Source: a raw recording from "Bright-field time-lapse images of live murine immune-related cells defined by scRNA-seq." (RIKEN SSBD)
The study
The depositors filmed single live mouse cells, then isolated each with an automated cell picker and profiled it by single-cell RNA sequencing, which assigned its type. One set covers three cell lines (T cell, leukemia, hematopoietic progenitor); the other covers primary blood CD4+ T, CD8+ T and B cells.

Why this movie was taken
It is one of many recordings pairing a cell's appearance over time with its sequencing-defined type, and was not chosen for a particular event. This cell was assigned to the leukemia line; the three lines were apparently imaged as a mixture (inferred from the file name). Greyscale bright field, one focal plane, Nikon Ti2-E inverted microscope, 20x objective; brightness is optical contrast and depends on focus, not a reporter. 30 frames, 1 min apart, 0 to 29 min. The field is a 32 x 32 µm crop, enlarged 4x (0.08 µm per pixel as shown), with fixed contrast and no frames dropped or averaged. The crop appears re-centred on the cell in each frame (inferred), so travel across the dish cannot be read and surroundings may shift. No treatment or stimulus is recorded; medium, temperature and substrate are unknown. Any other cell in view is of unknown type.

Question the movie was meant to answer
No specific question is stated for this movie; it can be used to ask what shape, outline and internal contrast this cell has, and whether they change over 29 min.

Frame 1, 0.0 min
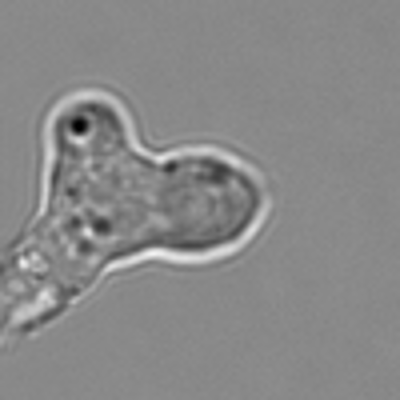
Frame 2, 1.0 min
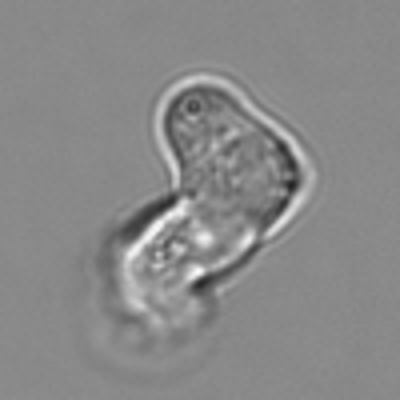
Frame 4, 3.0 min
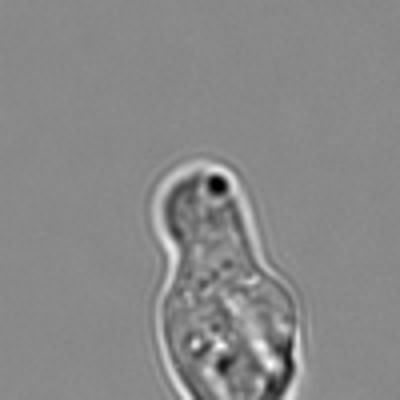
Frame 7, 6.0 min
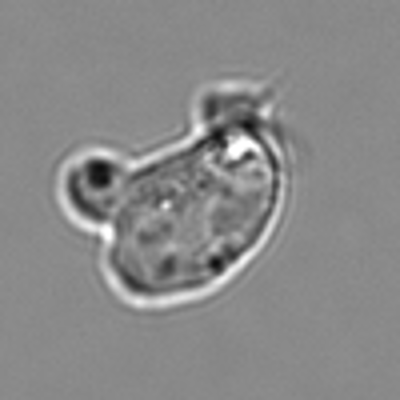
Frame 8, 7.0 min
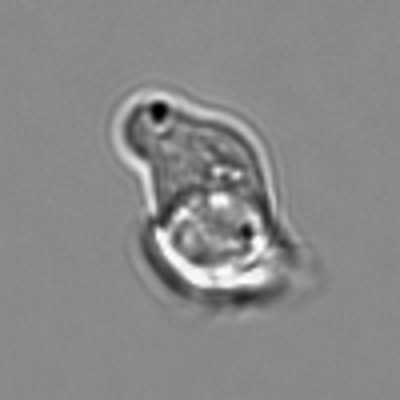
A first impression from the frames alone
A leukemia-line cell in a fast, hand-mirror amoeboid state, unlike the few other cells measured. The cell averages about 8 µm per minute and reaches about 15, while four other cells of the study moved a median of 1 to 2 µm per minute by the same measure. It keeps a knobbed handle behind a broad body for most of the recording. Hand-mirror shapes are known in leukemic lymphoblasts, but the lineage of this line is not given here. This cell was also sequenced, so a rare motile state could be compared directly with its gene expression. The cause could be intrinsic, or local adhesion, confinement or an unseen cue, and four comparison cells are few.

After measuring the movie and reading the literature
One leukemia cell crawls faster than five others
One of four filmed mouse leukemia-line cells crawled about 160 micrometres in half an hour with a knob trailing behind it, about three times faster on average than any of the five other cells measured, but a knobbed shape is also seen in the other three leukemia-line cells, and why this one is faster was not tested.

What could not be tested comes first: the paired transcriptome, the speed distribution of the whole line, any uropod marker and the uncropped field. So the cause of this cell's speed is unknown.

The cell crawls with a broad, ruffling body in front and a narrow handle ending in a dark knob behind. The depositors' crop follows it, which hides its travel, but the faint background texture registers between frames. After correcting misplaced frames, the cell averages 7.85 µm per minute, peaks at 14.7 and ends 163 µm from its start. Without the four least certain steps the mean is unchanged. The knob, tracked separately, travels equally far. The first reader's numbers are right.

The movement looks active. The body lies ahead of the knob in 28 or 29 of 29 steps, depending on which end of the step is used, while the path turns several times. Stage motion or flow is unlikely but not closed: the texture may partly belong to the camera, and no debris is in view. A cell with the same plate number averaged 1.2 µm per minute.

One of six cells, and one of four of this line, is this fast over half an hour; the other five average 1.2 to 2.7 µm per minute. The claim of a separate hand-mirror state is weaker. All three other leukemia-line cells show a knob by eye, two clearly; the single T-line cell does not, and the single progenitor has a blunt protrusion late. Two knobbed cells reach about 8 µm per minute briefly, and their best four-minute windows exceed this cell's slowest. Against that reading, the overlap compares extremes, one burst coincides with rounding or defocus, elongation does not predict speed here, and the half-hour averages do not overlap. The simplest account is one crawling programme used more continuously by this cell, but four cells cannot exclude two groups, and local conditions would explain the same data.

The biology is familiar. Human B-leukemia lines crawl with pronounced uropods and vary within a line (PMC9763939); hand-mirror form is described for migrating T cells (PMC2276041); polarised CLL cells outpace round ones (PMC7010256); immune-cell speeds above 10 µm per minute are quoted (PMC11520405). The probable source paper, Jin et al. 2023, could not be read. What is left is one fast cell and a usable method: speed can be recovered from these cropped movies, so all recordings could be ranked against their sequenced types.

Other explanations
(1) A distinct intrinsic fast state with its own transcriptome: about 10%. For: threefold gap. Against: shared knobbed shape, partly overlapping bursts. Expression not in this record; untested. (2) Local conditions (adhesion, confinement, cue, temperature or plate): about 15%, and compatible with the best explanation. Against a plate-wide effect: plate16_66, same plate number by file name, is the slowest (1.2 µm/min), though simultaneous filming is unknown. Local cues cannot be tested in a 32 µm crop. (3) Passive flow, stage motion or repositioning: about 3%. Against: trailing knob in 28-29 of 29 steps through several turns, and many sub-µm steps in plate16_66. Not closed: one of 15 movie pairs, from different plates, shares background texture (z 31.8, r 0.56), so the texture may belong partly to the camera, and the main movie shows no neighbour or debris to test against. (4) Registration or crop artefact creating the whole effect: about 1%; single late steps are less sure. (5) Wrong type call or doublet: untested; one outline, area 239 µm² within the others' 172-272.

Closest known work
Nearest: PMC9763939 (opened, passages): human B-cell leukemia lines MEC-1 and HG-3 crawl actively with pronounced uropods under agarose, HG-3 being variable in shape, with subpopulations differing in chemokine receptors and integrins in HG-3 and MINO, and a warning that protrusive non-migrating cells inflate measured speed. Same: uropod-led crawling and variation within a line. Different: human, confined, no transcriptome per tracked cell. PMC2276041 (opened, passages): migrating T cells in collagen are 'hand-mirror shaped' with a broad front and a trailing uropod. Same shape and polarity; other cell type, 3D matrix. PMC7010256 (opened, passages): 10-38% of patient CLL cells polarise spontaneously and polarised cells move faster than round ones. PMC11520405 (opened, passages): quotes immune-cell velocities >10 µm/min. PMC7349263 (opened, passages): tracks patient B-ALL cells over 12 h, counting rounded cells; no hand-mirror text found. PMC11081631 (opened, passages): picking method, other cells. PMC6305572 and PMC7655825 (abstracts only): link live imaging to single-cell RNA-seq. Left as new: only the speed of this one cell, and that speed can be recovered from these crops.

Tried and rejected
Position in the crop as a speed measure: rejected, its median is 1.9 µm/min because the crop follows the cell. Consecutive-pair registration and a single mosaic: rejected after false 31 and 119 µm steps. Speed tied to elongation: rho 0.08-0.41 across six cells, below 0.05 only in plate2_45 (P 0.027, uncorrected). Background from camera or dish: 1 of 15 movie pairs matched, suggestive only. Crop lagging the cell: r 0.07 in x, 0.56 in y, inconclusive. Could the processing have made the finding? Enlargement and fixed contrast cannot move a cell and no frames were averaged or dropped (record); the moving crop hides travel instead of creating it, but it cuts the cell at the edge in some frames, and choosing this movie for its fast cell after viewing favours an extreme. Not run: step-by-step knob tracking in the other movies, and the two unopened movies.

